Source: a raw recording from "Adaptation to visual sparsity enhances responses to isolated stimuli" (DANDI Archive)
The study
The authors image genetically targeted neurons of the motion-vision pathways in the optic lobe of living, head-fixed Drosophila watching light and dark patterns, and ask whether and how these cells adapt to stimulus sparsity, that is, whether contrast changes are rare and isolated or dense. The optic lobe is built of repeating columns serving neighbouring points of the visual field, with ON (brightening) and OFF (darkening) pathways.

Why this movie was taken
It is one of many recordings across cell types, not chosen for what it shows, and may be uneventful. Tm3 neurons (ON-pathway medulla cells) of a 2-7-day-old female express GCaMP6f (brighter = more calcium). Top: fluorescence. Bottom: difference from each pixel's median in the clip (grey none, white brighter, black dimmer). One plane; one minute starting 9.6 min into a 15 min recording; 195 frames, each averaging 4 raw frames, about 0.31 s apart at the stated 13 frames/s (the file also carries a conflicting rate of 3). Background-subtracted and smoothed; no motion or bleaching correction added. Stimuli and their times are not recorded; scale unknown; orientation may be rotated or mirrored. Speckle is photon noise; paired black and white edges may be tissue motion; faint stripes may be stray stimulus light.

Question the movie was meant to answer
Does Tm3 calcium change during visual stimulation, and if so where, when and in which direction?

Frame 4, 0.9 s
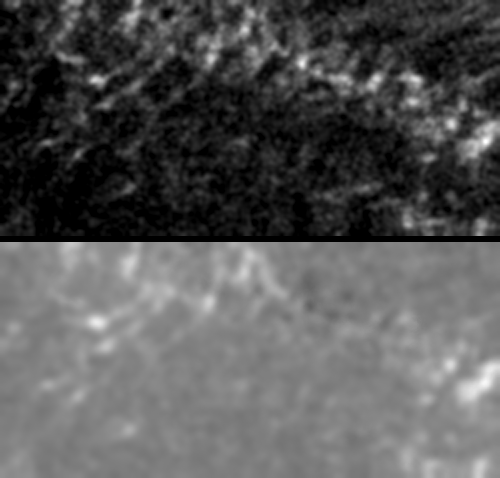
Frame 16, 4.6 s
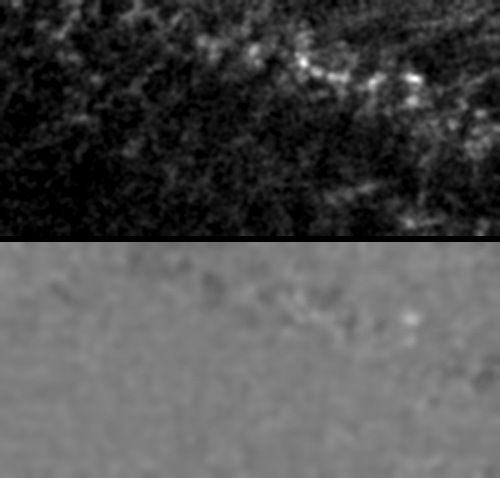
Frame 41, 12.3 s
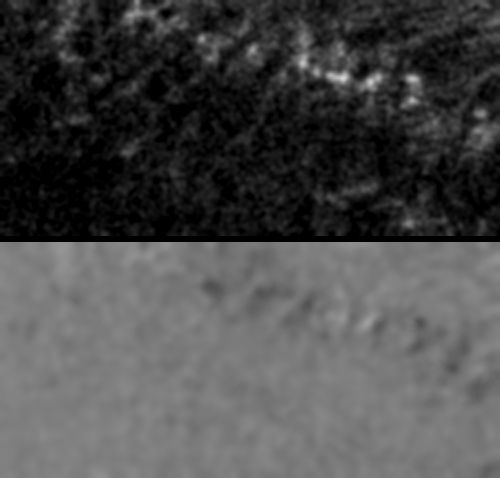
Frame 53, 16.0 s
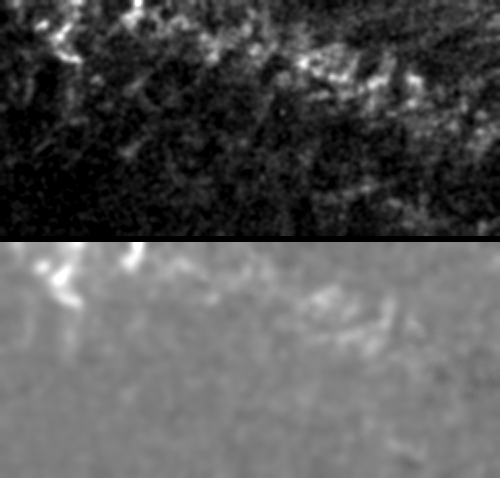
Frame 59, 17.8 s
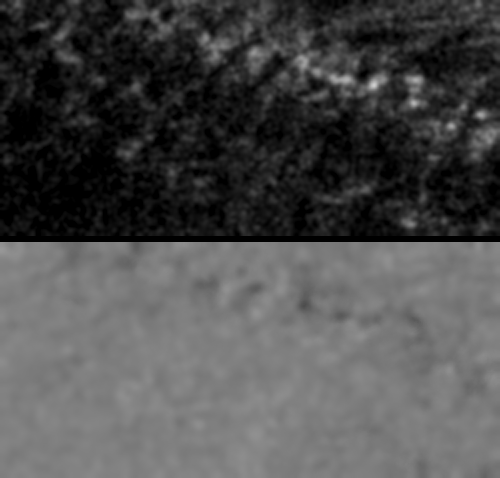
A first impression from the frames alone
The same two-ended activity pattern, in the same order, appears about 44 s apart. At 0.6-0.9 s and again at 44.3-44.6 s, the hook-side network, the oblique neurites along their length and the small boutons beside them load first. About one frame later the extreme far end and the detached arbors near it surge. The central band, usually the most active part, stays weak both times. The notes treat these as two unrelated events. A recurring ensemble with the same order and lag would be unlikely for independent local inputs. It could be a repeated stimulus frame or sequence, a pattern with two bright regions flanking a dark one, or a fixed functional group of columns. A repeated stimulus would give an internal matched pair for comparing response size, which the summary says is lacking. Two occurrences may be chance, and the first is close to the clip start.

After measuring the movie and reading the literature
Two band ends light up together, varying order
Both ends of a band of light-responsive fly neurons lit up at the start of a one-minute recording and again about 44 seconds later with one end first both times, but of nine such paired events that end clearly led in only two, so a fixed order is not supported, while a repeated stimulus stretch can be neither shown nor ruled out.

The deciding tests, matching against the whole 15-minute recording, timing at 13 Hz and the stimulus log, cannot be run on these files. What follows rests on one minute from one fly.

The reported events are real. At about frame 4 and again at 145-148 the hook side and the far end rise by hundreds of raw units, without tissue shift beyond about a pixel. The bouton and oblique neurites lead the far end both times, by about one frame and then two to three, although the hook-net region rises later than the far end in event 1.

A fixed order came out against the claim. An objective count finds nine two-ended events: the hook side leads in two, the reported pair, the far end leads in five, and two are ties. A stricter threshold gives two of seven; a looser one gives four of twelve and reverses the second reported event. Over the whole clip the ends' changes correlate best at zero lag. The centre is weak in one of the two events.

Whether the episode recurs is less clear. At the exact lag reported, two-frame matches are at about the 95th-97th percentile overall and unremarkable within each end. Eight-frame windows go against my initial dismissal: frames 3-10 match 145-152 at the 99th percentile or above, and match 146-153 better still, first of 4,366 pairs once slow trends are removed, within each end separately and in frame order. But that best lag was chosen after the fact. Scored for order across all windows it ranks tenth or eleventh, behind pairs at unrelated lags; the reported lag ranks 377th or lower. Frames 65-72 match the first event as well overall, and there is no sharp repeat period. Another Tm3 movie contains clearer ordered matches at lags of 79-80 frames, and the best ordered repeat is stronger in all five other movies.

I therefore favour local responses that often coincide, without fixed order (about 65%), with a similar or repeated stimulus stretch next (about 27%). Both causes are inferred. L1 and L3 first-minute clips from two flies correlate at 0.68, fitting a shared timed stimulus, but that does not test this clip.

Averaging four raw frames and a single plane cannot create two distant rises 44 s apart, but the averaging puts one-frame lags at the limit of resolution and could hide or alter order. The excerpt starts at event 1, leaving little baseline, and is too short to test a 44 s period more than once.

Nearest opened paper: PMC3466426, on retinotopically ordered medulla responses in blowfly. Nothing new is established beyond it. The source abstract does not mention the pattern; the paper itself was not available.

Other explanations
1) A similar or repeated stimulus stretch about 44 s apart (about 27%). For: the 8-frame match, present in each end separately, in order at lag 143. Against: best lag is 143, not the reported 142; it ranks only 10-11 of 4,366 on order, behind pairs at unrelated lags; 3 v 65 matches as well (lag 62); similarity against lag is a broad swell with no sharp peak. Another Tm3 movie (rec_16123901) does show two ordered matches at lags 79-80 (22 v 102 and 101 v 180; order 0.32), so sharper repeats are detectable. Neither shown nor excluded.
2) Fixed functional group of columns in a fixed order (about 3%). Against: hook-first in only 2 of 9 events.
3) Slow rise in overall drive from about frame 140 as the sole cause (about 5%). It probably adds to event 2 but does not explain event 1.
4) Motion, splice or processing artefact (<1%): shifts within about 1 px; the events differ in detail.

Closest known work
Nearest opened: PMC3466426 (passages only), calcium imaging of blowfly medulla populations, with responses to moving edges and mention of retinotopic activation. Same in kind: spatially ordered, stimulus-driven medulla activity. Differs: species, dye labelling, known stimuli, no test of recurrence. What is left as new: nothing established; only an unexplained 8-frame resemblance at about 44 s in one clip.
PMC13211874 (passages only): Drosophila Mi1 and C2/C3 with ternary white noise and moving bars repeated at least three times per fly; shows that repeated stimuli are routine in such work. Not Tm3.
PMC8371135 (passages only): places Tm3 with Mi1 as central inputs to T4; background.
PMC10522332 and PMC5435463 (search hits, not opened): background.

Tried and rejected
Cannot be run: template search in the full 15-min recording, lags at raw 13 Hz, comparison with the stimulus log. These are the deciding tests.
Run: motion and splice check; all-pairs correlation (its trend-removed distribution gave NaN, so redone in 21, 26, 31, 32); region traces; circular-shift null; similarity against lag; window matches by region, order shuffles and objective event count; order statistic over all windows here and in five movies.
Corrected after checking: my first draft said matches within each end were near chance; that holds for two-frame matches at lag 142, not for 8 frames or lag 143. The shuffle p=0.0008 is for a lag chosen after seeing the data and ignores the many pairs searched, so the all-window rank is the fairer figure. In a check frames 65-66 fall outside the top two-ended list; they enter by the peak criterion of a check. Regions were hand-drawn. Positive control: frames 8-9 v 69-71 match at 0.60-0.64.
Event 1 starts at the clip edge, so its baseline is one or two frames.

